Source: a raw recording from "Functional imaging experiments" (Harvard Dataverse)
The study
Two-photon imaging of one mushroom body output neuron type (MBON03, MBON04 or MBON22) in 27 tethered adult Drosophila on an air-supported ball, each recorded in five 5-minute trials: alone, before a second fly is let in, just after it enters, and 1 h and 2 h later.

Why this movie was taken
It is trial 2 for one female, inferred from the file label to be single-housed; the second fly is in a waiting room, out of sight. Her first, alone trial is the control. No timed stimulus; walking is not shown. Neurites of MBON22 (MBON-calyx) express GCaMP6s and tdTomato. Three panels show one field: top, green, GCaMP6s (calcium); middle, GCaMP6s dF/F, black (0 or less) through purple and orange to pale yellow (1 or more), relative to each pixel's 20th percentile, with dim pixels damped; bottom, magenta, tdTomato, a calcium-insensitive marker. Single plane, 0.386 µm/pixel, orientation unknown; 300 frames, 1.00 s apart, each the mean of 8 raw frames, rigidly aligned and smoothed; edges exposed by alignment are filled by reflection. Focal drift, deformation and bleaching are uncorrected, so changes shared with tdTomato may not be calcium. The authors excluded the first minute, as scanning onset appeared to affect fluorescence.

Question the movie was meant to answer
What is the activity of MBON22 neurites while the second fly is present but out of sight?

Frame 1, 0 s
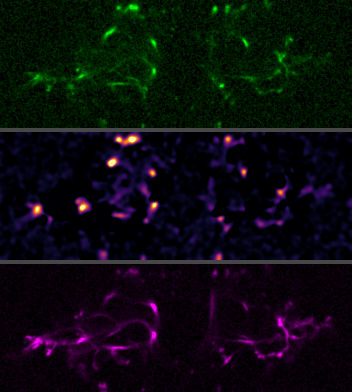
MBON22 is a mushroom body output neuron, one per hemisphere, with dendrites in the main calyx, the posterior pedunculus and the ventral lateral horn and axon terminals in the crepine of both sides (PMC4273437). The main calyx gets over 90% of its sensory information from olfactory projection neurons (PMC7909955), which contact Kenyon cell dendrites there, and MBON22 carries activity from this input region onward. Depolarization opens voltage-gated calcium channels, and GCaMP6s reports the resulting calcium rise, decaying over a second or more, so one-second averages show sustained or clustered activity rather than single spikes. The experiment asks how active these neurites are while another fly is nearby but unseen; odour, sound or vibration might still reach her, though no cue is timed.

The tdTomato marker shows thin, branched neurites on both sides of a sparse gap, probably the midline, as expected for a bilateral pair. GCaMP6s dF/F is high only in scattered short segments, strongest on one side. Much of the long branches that are bright in tdTomato stays dim in GCaMP6s, with dF/F at or below zero. Isolated spots beside such gaps are what tissue lying away from its usual depth would produce, so they do not show a widely raised calcium state. Scanning onset may also have altered the brightness. Nothing here can yet be credited to the hidden fly.

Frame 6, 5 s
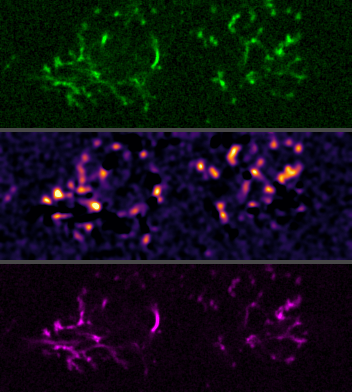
Two things probably happen at once: the fly's brain moves in depth, bringing other parts of the MBON22 arbors into the imaged plane, and GCaMP6s signal rises in both arbors. From 0 to 3 s the tdTomato branches hold nearly the same layout, with weak GCaMP6s. Between 3 and 5 s the long arcs give way to short, bushy twigs and scattered fragments on both sides, far too fast for neurites to grow or retract. Calcium-insensitive tdTomato and GCaMP6s change layout together, as expected if tissue was displaced, perhaps by leg, proboscis or gut movements, though microscope drift is possible.

Displacement does not explain everything. Between 3 and 4 s GCaMP6s gains about 50-60% over the arbors while tdTomato gains under 20%, and by 5 s the ratio of the two on visible neurites is nearly twice that at 3 s on both sides. A shared calcium rise would do this, but the same fly's alone trial also opens with a low ratio that climbs over its first ten seconds, so scanning onset is a strong alternative.

dF/F nearly vanishes at 4 s although GCaMP6s branches remain clear, so that section probably resembles the one setting the baseline; new hot spots at 5 s mostly coincide with newly arrived tdTomato pieces. No response to the unseen fly can be identified.

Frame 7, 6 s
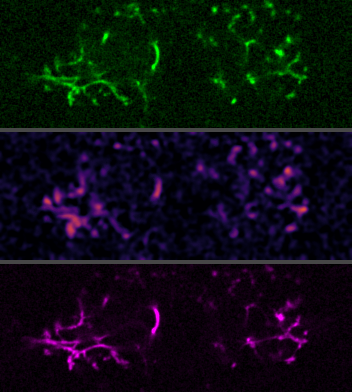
The brain probably moved back toward the depth that sets the baseline, so the plane again runs along MBON22's longer branches. On one side, tdTomato fragments give way to continuous arching neurites with short side twigs; on the other, a forked branch becomes clearer while several pieces nearer the midline fade. GCaMP6s shows much the same rearrangement. A return within about a second favours a brief shift caused by the fly's own movement over steady microscope drift, though her behaviour is not shown.

The intense dF/F spots of 5 s shrink or fade, and the below-baseline gaps along the main branches largely fill in. Paired excess and deficit is what a displaced arbor would produce, so the spots need not have been local calcium events. Moderate dF/F remains along branches on both sides. It could be a modest, shared calcium elevation, but tdTomato is also strong there, so residual depth mismatch remains possible. This is still within the excluded first minute, and nothing points to the hidden fly.

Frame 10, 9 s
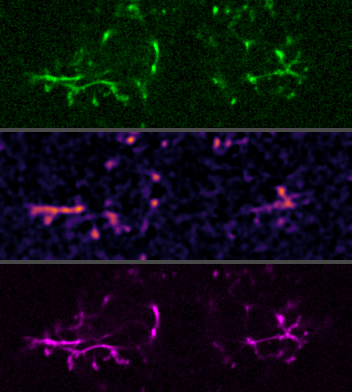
The imaged plane probably shifted in depth again between 7 and 8 s, after holding steady from 6 to 7 s, so it now cuts other parts of the MBON22 arbors; the shift is slightly further along at 9 s. On one side, the long, nearly straight neurite strengthens in tdTomato as well as GCaMP6s, while the side twigs beside it fade. On the other, the fork's link toward the midline becomes clearer in GCaMP6s, while outlying pieces fade.

The arched neurite nearest the midline is a useful test: its dF/F moves from the middle to two separate ends, and tdTomato also splits into two brighter parts. A tilted, curved process crossing the plane would do this, whereas a calcium rise alone would not change tdTomato.

The strong dF/F along the straight neurite could include some calcium, but its tdTomato gain offers a simpler explanation. The return inferred at 6 s was therefore not a lasting one, which weakens my preference for a brief body movement over drift.

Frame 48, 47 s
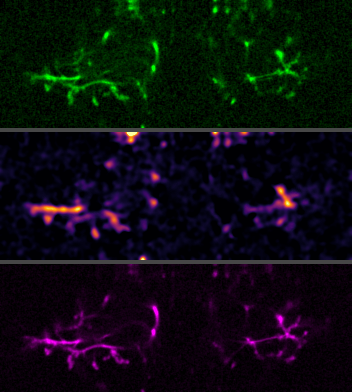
MBON22 calcium probably fell and recovered here in the arbors on both sides, the first change that neither focus nor the opening seconds of scanning easily explains. GCaMP6s dF/F is high at 15 s, dips briefly by 18 s and is back by 22 s. It then nearly disappears at 28 s, with GCaMP6s down by about a quarter to a third, and has returned by 33-34 s. It dips slightly at 41 s, then GCaMP6s gains about 15% by 47 s, when dF/F is strong along the straight neurite and the opposite fork. Meanwhile tdTomato keeps nearly the same branch layout and changes by only a few percent, although small depth shifts could still contribute.

Near-simultaneous loss in both arbors suggests a shared cause, possibly reduced calyx input or a brain-wide state change such as a pause in movement, but neither is shown. The intense spots at the field margin are unreliable because of edge filling. With no timed cue, and still in the excluded minute, the fluctuation cannot be linked to the hidden fly.

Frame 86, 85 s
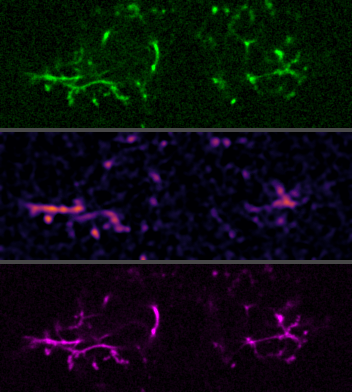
MBON22 calcium probably rose to a small peak, sank by about a quarter, recovered and eased again, in both arbors together. GCaMP6s is high near 53 s and falls through 60 s to 69 s by 21-25%, while tdTomato loses only about 2%. From 69 to 77 s it regains 25-32% with tdTomato unchanged in nearly the same layout, so this recovery also fits rising calcium. It weakens again by 84 s; some of that last decline is depth, because the straight neurite thins in tdTomato too. Varying calyx input or a change in brain state could drive these swings, but neither is shown.

The bright spots at 66 s more likely reflect tissue displacement. The straight neurite gains dF/F as the arching branch loses it, tdTomato thins along that branch, the arch near the midline splits into two spots, and GCaMP6s over both arbors is low.

Because the baseline is each pixel's 20th percentile, dF/F above it need not mean strong activation. The excluded minute is over, but nothing yet identifies a response to the hidden fly.

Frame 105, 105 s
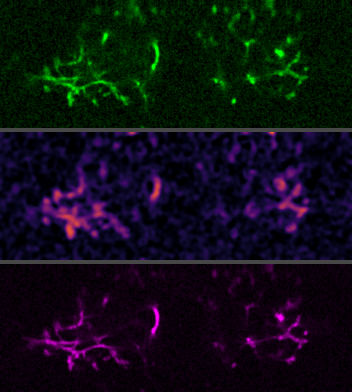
MBON22 calcium probably climbed to a broad peak near 97 s in both arbors, then eased, while small back-and-forth depth shifts changed which neurites showed it. From 85 to 97 s GCaMP6s gains about a quarter on both sides with tdTomato within about 2%, and by 95-97 s dF/F fills the straight neurite, the arching branch, the side twigs and the opposite fork. From 97 to 102 s GCaMP6s loses 13-15% while tdTomato brightness and layout are nearly identical, so this decline is also best read as calcium; it partly recovers by 105 s. A slow rise and fall in shared calyx input or brain state would fit.

Depth adds its own pattern. At 91 and 99 s dF/F is strongest along the straight neurite, whereas at 95-97 s and at 105 s it includes the twigs, and the arch near the midline is one continuous segment instead of two ends. By 105 s tdTomato weakens along the straight neurite, so activity has probably not moved between branches. The reversal at 99 s argues against steady one-way drift and favours brain movement, perhaps from the fly's own activity, though that is not shown. Nothing here singles out the unseen fly as a cause.

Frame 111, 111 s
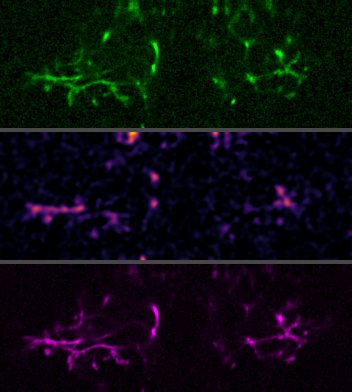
MBON22 calcium probably dropped quickly from the raised level shared by both arbors. Between 105 and 107 s GCaMP6s falls by 20-23% and dF/F fades along the branches and twigs on one side and the fork on the other, then stays low through 109 s with at most a slight recovery at 110 s. Meanwhile tdTomato loses only 3-5% in nearly the same layout, and the arch near the midline remains one segment, so the plane probably held its depth. A fall over about two seconds fits calcium clearance plus GCaMP6s's slow decay after shared input dropped. It also implies that the twig signal at 105 s was partly calcium. The arch stays relatively bright, perhaps because its baseline was set at another depth.

At 111 s, tissue displacement abruptly takes over again. The straight neurite's outer part gains dF/F and tdTomato, twigs dim, and the arch splits into two spots, while GCaMP6s over the arbors as a whole hardly changes. No cue from the unseen fly is identified.

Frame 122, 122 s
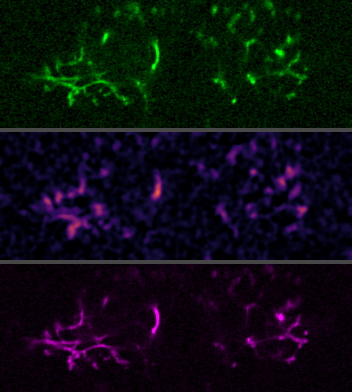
MBON22 calcium probably rose, eased and rose again in both arbors while the brain kept moving in depth. By 113 s the plane is back in the side twigs and the midline arch is one segment again; dF/F is raised along most branches on both sides. From 113 to 117 s GCaMP6s slips by only 6-7%, with the tdTomato layout nearly unchanged, so this decline is small but probably calcium.

The best evidence comes from similar depths. At 118 s the arch splits again, as at 111 s, and tdTomato has much the same layout, yet GCaMP6s is 17-22% stronger, with dF/F along the straight neurite, the arching branch and the opposite fork. At 119 s it drops by 12-15% on both sides in nearly unchanged tdTomato, and it is back at 120 s despite another depth change. A dip lasting about a second is near the limit of what GCaMP6s can follow, so a brief loss of input or a small depth change could explain it. By 122 s the signal weakens along the main branches, with tdTomato also slightly thinner.

Shared input or brain state could drive such fluctuations, and a split arch does not exclude calcium. No link to the hidden fly is shown.

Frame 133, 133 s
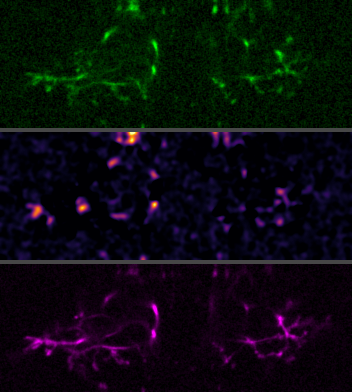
MBON22 calcium probably sank toward its low level in both arbors before the brain shifted depth again. From 122 to 127 s GCaMP6s falls by 16-21% and dF/F fades from twigs and main branches on one side and from the opposite fork, while tdTomato keeps nearly the same layout and brightness. A faint return in the twigs at 129 s may reflect a small depth change. Signal brightens slightly at 130 s and by 131 s is back near its 129 s level. At 131 s, in a layout close to that of 122 s, GCaMP6s is still 11-15% weaker with tdTomato equal, so the decline has largely lasted. Falling shared input or a quieter brain state would fit.

By 133 s, displaced tissue dominates: tdTomato is strong along the straight neurite and the fork, the midline arch splits, and twigs fade. GCaMP6s stays comparatively dim, and dF/F is confined to isolated spots instead of filling branches as at 118 s, so calcium is probably still low. Nothing ties this decline to the hidden fly.

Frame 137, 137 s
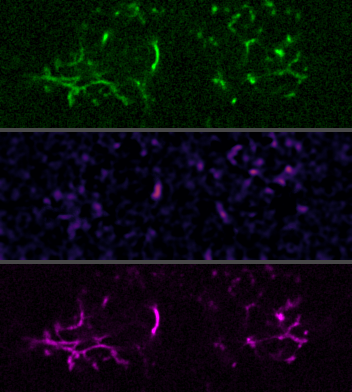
MBON22 calcium probably stays near its low level in both arbors as the brain shifts back in depth. The isolated dF/F spots of 133 s are almost gone at 134 s, just as tdTomato thins at the straight neurite's outer end, side twigs return and the midline arch rejoins. That coincidence supports displaced tissue as their cause.

From 135 to 137 s the tdTomato layout holds nearly steady, and its main branches and twigs are bright, yet dF/F along them is only faint. At 113 s, in a similar plane, dF/F was raised along most branches, so missing tissue does not easily explain the low signal now. Weak shared calyx input or a quiet brain state would fit. Near-baseline dF/F does not mean silence, because the baseline is itself a low percentile of this trial.

The arch's signal flickers, and a few small spots in the opposite arbor at 137 s are too weak to call a recovery. The unseen fly evokes no identifiable response here.

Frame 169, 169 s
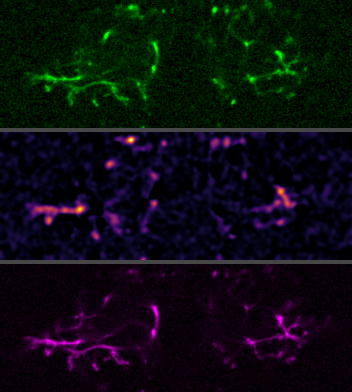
MBON22 calcium probably sank to its lowest level since the opening seconds in both arbors, and began to recover before dF/F visibly returned. From 137 to 158 s GCaMP6s loses about 30-40% and dF/F falls to or below baseline, while tdTomato in a similar layout keeps its brightness. Missing tissue therefore does not easily explain the loss, and bleaching cannot explain a loss that reverses. A lasting drop in calyx input, or a quiet brain state, would fit this slow sinking.

Abrupt depth shifts interrupt it near 149-151 and 159-161 s. The midline arch splits and dF/F breaks into a few spots, but GCaMP6s stays dim, so these are probably displaced tissue in a low-calcium state.

From 157 to 163 s GCaMP6s already regains about 30% with tdTomato steady, although dF/F remains near zero. Between 164 and 169 s, dF/F jumps along the straight neurite and the opposite fork. Displacement contributes, since twigs fade and the arch splits. Yet in a similar plane at 151 s there were only spots, and GCaMP6s is now 1.7-2 times as strong with tdTomato only 6-13% brighter. A shared calcium rise is therefore likely. Without a timed cue, it cannot be attributed to the hidden fly.

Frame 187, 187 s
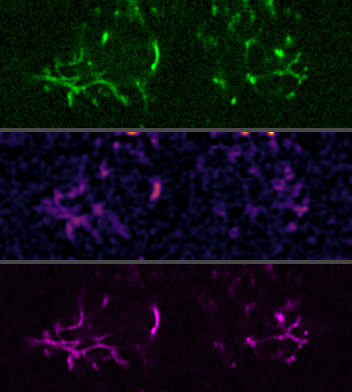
MBON22 calcium probably peaked at about 173 s in both arbors, sank, then rose again as the brain kept shifting depth. From 169 to 173 s GCaMP6s gains about a quarter while tdTomato gains only 3-6%, and dF/F spreads along the arching branch as well as the straight neurite and opposite fork. This supports the shared calcium rise proposed at 169 s.

From 173 to 178 s GCaMP6s loses 12-14% with tdTomato steady. The midline arch's two dF/F spots join by 178 s, so a small displacement contributes, but the loss continues through 181 s with little change in tdTomato, which better fits falling calcium.

Between 182 and 183 s GCaMP6s rises by about 12% on both sides while the tdTomato layout holds. The strong dF/F at 184 s comes with a split arch, but in the nearly identical plane of 171 s GCaMP6s was 12-14% weaker, so calcium is probably part of it. By 187 s the plane has moved into the side twigs, yet dF/F is modestly raised across both arbors, unlike the near-baseline signal in similar planes at 137-158 s. Varying calyx input or brain state could drive this; no cue links it to the hidden fly.

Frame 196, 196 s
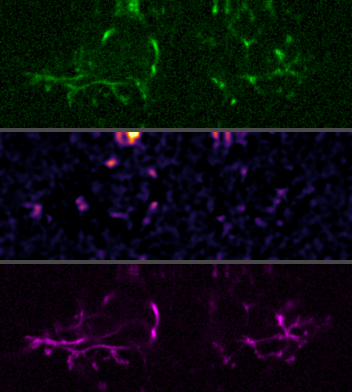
MBON22 calcium probably fell from its modest elevation to one of its lowest levels again, before the brain shifted depth at the end. Between 187 and 195 s, tdTomato keeps nearly the same layout and brightness. GCaMP6s nevertheless dims, and dF/F fades in both arbors, most clearly from 189 to 191 s, then drops to or below baseline along the main branches by 193–195 s. Loss over a few seconds fits calcium clearance plus sensor decay after shared calyx input weakened or brain state quietened. It also supports the raised calcium inferred at 187 s.

The midline arch loses its dF/F too while its tdTomato stays bright, so its signal was probably partly calcium rather than only the depth effect I suggested at 111 s.

By 196 s the arch splits, and tdTomato strengthens along the straight neurite and the opposite fork. As at 133 s, dF/F appears only as isolated spots, so displaced tissue explains them better than renewed activity. No response to the hidden fly is identifiable.

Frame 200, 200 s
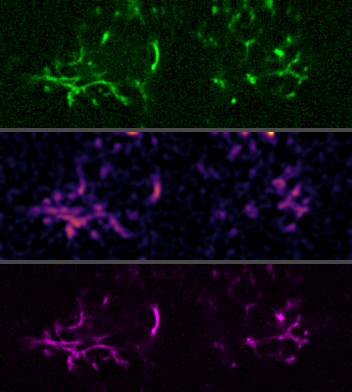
MBON22 calcium probably rose in both arbors within about a second and then stayed up, reversing the low state of 193-196 s. Between 196 and 197 s, GCaMP6s brightens by roughly 50-65% and dF/F fills the straight neurite, the arching branch and the opposite fork, then strengthens further through 199 s. tdTomato gains 11-19% over the same second as the plane moves partly back, so displacement contributes but does not easily explain the rise. It also supports reading the isolated spots at 196 s as displaced tissue with little calcium.

By 200 s the plane has returned to the side twigs and the arch is one segment. In the similar plane of 195 s dF/F was at or below baseline; GCaMP6s is now 60-80% stronger while tdTomato is essentially equal. This is the cleanest evidence that calcium is higher.

The brain shift came about a second before the rise. The fly's movement might accompany a change in brain state or calyx input, but the 133 s shift brought no such rise, and no cue from the hidden fly is shown.

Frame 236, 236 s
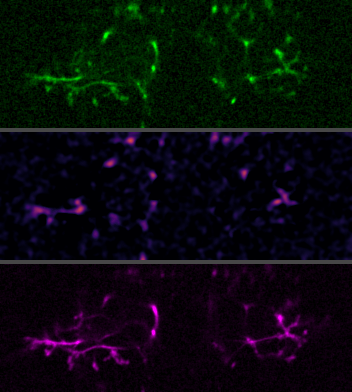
MBON22 calcium probably swung several times around a raised level in both arbors, then fell before displaced tissue took over. GCaMP6s eases by about a tenth from 206 to 212 s, is strong again by 217-218 s along branches and twigs on one side and in the opposite fork, and weakens by 224 s. Over these samples tdTomato keeps nearly the same layout and brightness and the midline arch stays one segment, so a shared rise and fall in calyx input or brain state fits better than depth.

From 225 to 229 s GCaMP6s gains 19-28% in nearly the same layout, with tdTomato only 2-4% brighter, so another shared calcium rise is likely despite a one-second depth shift at 227 s. At 230 s dF/F is patchy: twigs and arch are strong while the straight neurite's outer part drops out, because the plane lies toward the twigs. GCaMP6s then loses about a fifth by 235 s, with tdTomato nearly steady.

By 236 s the plane has moved the other way. The arch splits, and dF/F is limited to parts of the straight neurite, the fork's centre and isolated spots while GCaMP6s is dim elsewhere, so calcium is probably low. These repeated fluctuations have no identifiable link to the hidden fly.

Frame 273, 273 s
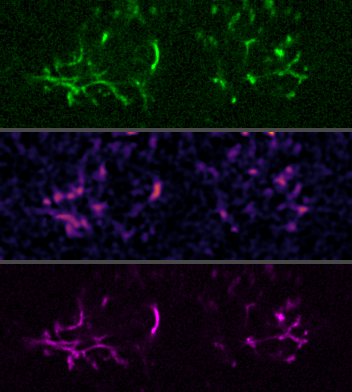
MBON22 calcium probably rose and fell repeatedly in both arbors, each swing lasting several seconds. Signal returns at 238-239 s as the plane comes back to the side twigs and the midline arch rejoins. Between 238 and 240 s GCaMP6s then drops by a quarter with tdTomato almost unchanged. It gains 23-30% from 242 to 250 s in nearly the same layout, fades by 254 s, returns by 259 s, and sinks through 261 s to its lowest point at about 265 s. By 267 s it is rising again, and by 273 s GCaMP6s is about a third above its 265 s level with no tdTomato gain. Changing calyx input or brain state fits, although small depth shifts toward the twigs add to some of these changes. Faint dF/F also rises between neurites toward 273 s, but the tdTomato background rises with it, so that haze is not calcium; the branch signal grows well beyond it.

The arch keeps its dF/F at 261 s when other branches are nearly dark, but loses about half of it by 265 s. It follows the shared swings, less deeply than the main branches do. Nothing identifies the hidden fly as the cause.

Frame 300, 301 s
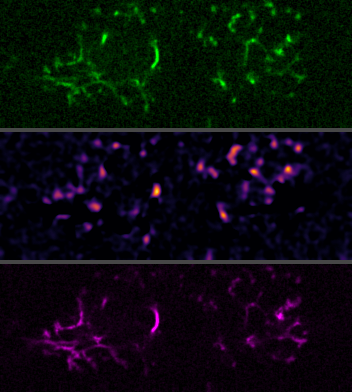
MBON22 calcium probably peaked at 275-277 s in both arbors, fell, and rose once more before the trial's end. By 277 s GCaMP6s dF/F fills the straight neurite, the arching branch and the opposite fork; the straight neurite also gains tdTomato, so a small depth shift adds to the peak. GCaMP6s loses about a quarter by 281 s, against a 2-6% loss of tdTomato, then rebounds slightly by 283 s, as expected if shared calyx input or brain state subsided and wavered.

From 288 s dF/F breaks into spots as the plane drifts, yet a shared rise continues underneath: from 287 to 291 s GCaMP6s gains 22-30% on both sides with tdTomato only 3-4% brighter in nearly the same layout. From 290 to 297 s it falls by about a quarter on both sides with tdTomato almost unchanged. By 296-301 s a hooked neurite in the opposite arbor gains tdTomato and dF/F while the fork fades in both. This gradual change suggests that slow drift adds to the abrupt brain movements.

The trial thus supports recurrent bilateral calcium fluctuations. Swings of similar size and duration also occur in the same fly's alone trial, so they cannot be credited to the hidden fly.

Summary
MBON22 has dendrites in the calyx, posterior pedunculus and ventral lateral horn and terminals in the crepine of both sides (PMC4273437); the main calyx receives mainly olfactory input (PMC7909955). GCaMP6s reports calcium over seconds here, not single spikes. After the first minute the GCaMP6s/tdTomato ratio in the two arbors moved together (correlation 0.97) with no lag at one-second sampling. The ratio was lowest in the opening seconds, probably partly from scanning onset. GCaMP6s fell by a quarter to a third at 28 s and recovered by 33-34 s, climbed to a peak near 97 s, dropped at 105-107 s, then sank to a long low at 144-163 s. It peaked near 173 s, was low at 192-196 s and rose sharply at 196-197 s. Later swings lasted several seconds each, with lows near 240, 254 and 265 s and peaks near 277 and 291 s. Tissue displacement repeatedly changed which neurites were imaged: abruptly at 4-5, 133, 149-151, 159-161, 196, 227 and 236 s, probably through the fly's movements, and more gradually after 288 s. Many isolated dF/F spots, including those at 0, 133, 151 and 196 s, probably reflect displacement.

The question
The movie answers partly. MBON22 neurites were neither silent nor steadily active while the second fly was out of sight: they had modest bilateral calcium rises and falls lasting seconds to tens of seconds. The best evidence comes from similar depths, where tdTomato hardly changed: GCaMP6s fell by about 30-40% from 137 to 158 s and by about 20-25% from 189 to 191 s, and was 60-80% stronger at 200 s than at 195 s. The alone trial of the same fly shows the same kind of behaviour. Its ratio varied about as much (roughly 15%, against 16% here), was also shared by the two sides (0.93), and had low spells at about 166-175, 210-219 and 248-258 s. Nothing here therefore marks the fluctuations as a response to the hidden fly. This is one fly with one trial of each kind, and the baseline comes from within each trial, so a change in absolute level could have been missed.

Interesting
First, both arbors brighten and dim together within a second. This could mean shared calyx drive or a brain-wide state; in other work, activity across much of the fly brain changes with walking (PMC10168698). I am confident in the co-fluctuation, but not in its cause. Fast volumetric imaging with tdTomato correction, alongside walking records and with the antennae removed, would test it.

Second, tissue shifted at 196 s about a second before calcium rose sharply, but abrupt shifts elsewhere in this trial and in the alone trial were followed by rises and falls alike. Movement might sometimes accompany a state change; confidence is low. Aligning many shifts with leg, proboscis and abdomen video would test this.

Third, the arch near the midline follows the shared swings (correlation 0.90) but less deeply: its ratio stays above the arbors' at 261-265 s and below it at 277 s. It might be a compartment with different calcium handling or input, but its changing position in the plane is as likely, so confidence is low. Tracing it against the connectome and imaging the whole neuron in volume would decide.

